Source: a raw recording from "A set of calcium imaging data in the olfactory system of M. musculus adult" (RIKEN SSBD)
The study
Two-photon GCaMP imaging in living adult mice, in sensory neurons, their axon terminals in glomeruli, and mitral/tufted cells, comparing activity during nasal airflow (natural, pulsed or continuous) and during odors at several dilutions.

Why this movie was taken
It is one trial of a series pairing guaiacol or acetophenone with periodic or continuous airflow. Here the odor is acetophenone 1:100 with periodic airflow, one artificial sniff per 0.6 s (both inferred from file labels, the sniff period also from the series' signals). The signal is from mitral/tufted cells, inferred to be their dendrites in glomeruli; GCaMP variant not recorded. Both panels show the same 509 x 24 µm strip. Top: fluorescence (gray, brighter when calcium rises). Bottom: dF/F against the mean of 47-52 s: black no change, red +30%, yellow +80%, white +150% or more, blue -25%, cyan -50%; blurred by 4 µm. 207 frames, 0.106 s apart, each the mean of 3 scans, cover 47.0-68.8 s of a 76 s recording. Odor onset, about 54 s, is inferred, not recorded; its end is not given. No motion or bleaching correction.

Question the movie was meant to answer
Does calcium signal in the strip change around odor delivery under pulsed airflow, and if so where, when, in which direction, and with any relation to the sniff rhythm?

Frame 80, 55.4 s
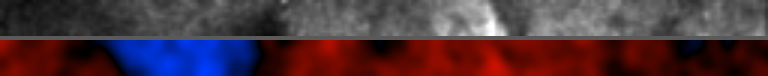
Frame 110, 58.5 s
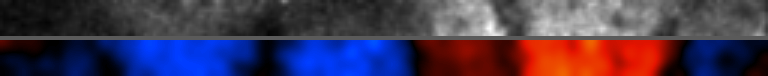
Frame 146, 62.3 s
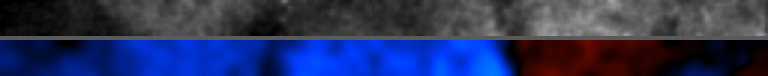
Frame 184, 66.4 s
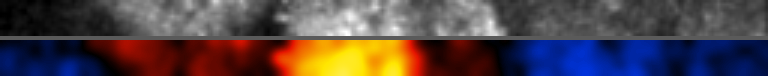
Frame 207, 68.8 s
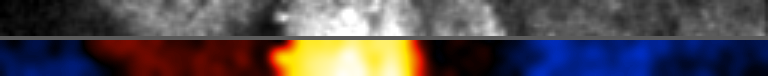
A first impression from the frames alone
A suppressed glomerulus rebounds late and keeps gaining with each sniff, surpassing its odor-onset response. Seen: the unit jumps to about 78% at 54.6 s and is suppressed with almost no rhythm from about 55.6 to 63.3 s. It stirs at 63.4 s, about 3 s after the probable odor end, and grows over successive sniffs to about 110% at 68.8 s without a plateau. Known: sensory neurons can desensitize or enter depolarization block at high drive, and neurons can rebound after inhibition. Inference: the dendrites may be reading falling mucus odorant on a bell-shaped dose response, active at low and high-but-brief exposure and silent during sustained exposure. A growth lasting over 5 s looks slow for simple membrane rebound. Recurrence in the second acetophenone trial, and absence with guaiacol, come from the earlier analysis of the series.

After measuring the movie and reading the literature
Silenced smell unit returns late, off-beat, and growing
In a mouse's smell centre, one small unit answered the first sniffs of a strong odor, fell silent while the odor lasted, then in both trials came back about three seconds after the odor probably ended, growing over successive sniffs and pulsing about half a sniff cycle away from its earlier rhythm; why is not known.

The cause cannot be settled here: no sensory terminals, airflow trace, dilution series or odor-free trial exist in these files, and everything below is one territory in one animal.

What is seen is firm. In 2 of 2 acetophenone trials the mitral/tufted dendrites of the dim territory rise 77% on the first odor sniff, respond more weakly to the second, then lose all rhythm and fall to about 30% below baseline. Even the airflow rhythm disappears, from an amplitude of 0.25 to 0.009, close to fit noise. Guaiacol trials place odor end near 60.4 s. The unit stays quiet for another 2.4-3 s and then grows, 8 of 8 sniff steps upward in one trial and 7 of 8 in the other, passing its onset response. Growth is slowing by the end, and the record stops. In 0 of 4 guaiacol trials does this happen; the unit follows that odor throughout, though those trials also differ in dilution and file order.

The reader missed that the rhythm returns about half a cycle away: -70 to -77 degrees before odor, +119 to +127 after, in non-overlapping windows, while the distant unit moves at most 18 degrees. So the old airflow response is not simply amplified. Averaging three scans per frame, clipping, drift and display scaling cannot make this.

Two explanations are about equally likely. Sensory silencing at high dose, with recovery as odorant clears, fits the lost airflow rhythm, the outlasting silence and the slow overshoot, and published glutamate imaging shows that M/T suppression usually mirrors input (PMC8059884). Against it, only 1 of 2 units with the onset-then-silent pattern returned; late troughs rise above baseline, so inhalation does not fully re-block the input; and wild-type sensory neurons resisted silencing in PMC7198493. Bulbar inhibition with release fits the order of events: dim falls below baseline after the right-hand units activate and returns after the larger one fades. I withdraw an earlier timing argument against it. Against it, the distant suppressed unit recovers promptly without overshoot, and strong distant activity under guaiacol does not suppress dim.

The nearest known work is PMC13066794, which reports rebound of suppressed glomeruli in mice. What remains new, relative to the passages read, is onset response, silence and near-antiphase growing return in a single glomerulus. The probable source paper (Iwata et al. 2017, inferred) could not be opened and may plot it. Terminals and dendrites imaged together with airflow, across dilutions, would decide: block predicts silent terminals and an earlier return at lower dose; release of inhibition predicts terminals that stay active.

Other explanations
(1) Bulb circuit: lateral or local inhibition, then release or rebound (OFF response), about 40%. FOR: dim goes below baseline only from about 55.6 s, after the two right-hand units become active, and returns after the larger one decays at about 62 s; PMC13066794 proposes release of inhibition. My earlier point that dim was falling before the right-hand unit rose is withdrawn: after guaiacol onset dim falls just as fast, so it is the ordinary decay of one transient. AGAINST: the distant suppressed unit regains baseline amplitude by about 62-63 s without overshoot; growth lasting 5 s is slow for simple release; strong distant activity does not suppress dim.
(2) Change of output population, tufted-like to mitral-like phase, about 10%. FOR: near-antiphase shift. AGAINST: all columns shift together; cell types not resolved.
(3) Late or residual odor delivery from tubing or contaminant, without sensory block, about 7%. FOR: no stimulus trace. AGAINST: growth for 5 s, exceeding onset.
(4) Artefact, about 3%. Each frame averages 3 scans at 0.106 s, 5.7 frames per sniff: this blurs peaks but cannot create a silent period, a 5 s growth or a half-cycle shift in one unit while neighbours keep theirs. The 47-52 s baseline and unsubtracted offset alter dF/F sizes, not sign, timing or phase. The record stops at 68.8 of 76 s, so later plateau or decline is unseen.

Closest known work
Nearest: PMC13066794 (opened), mouse mitral/tufted glomerular imaging with acetophenone among its odors. Same: rebound excitation of glomeruli after suppression during odor. Left as new relative to the passages read: one glomerulus that is ON, then silent, then OFF, with its sniff rhythm returning near antiphase and growing.
PMC8059884 (opened): higher concentration turns sniff-following glutamate input into adapting responses; M/T suppression mostly mirrors input suppression. No late rebound in the passages read.
PMC7198493 (opened): silencing of OMP-knockout sensory neurons by odor or puffs; wild types not silenced.
PMC11908152 (opened): non-monotonic M/T glomeruli, commoner in sensitive ones, attributed to inhibition: a circuit route to the same bell-shaped curve.
PMC7378796 (opened): sniff-locking phases and odor phase advance; no post-odor inversion found.
PMC6397952 (opened): M/T responses to concentration decrements.
PMC7335155 and PMC6597857, opened: no such case found.

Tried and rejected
Drift, repeated frames, clipping, saturation, gamma and contrast stretch: none accounts for the effect. Spill from the bright neighbour: rejected by matching edges and by phase. General slip in sniff timing: rejected, the distant rhythm stays within 18 deg. Phase scatter from overlapping windows: redone without overlap, same result. My order-of-onset argument against lateral inhibition: withdrawn. Lead versus lag of the half cycle: undecidable without airflow. Locating the source paper: failed.

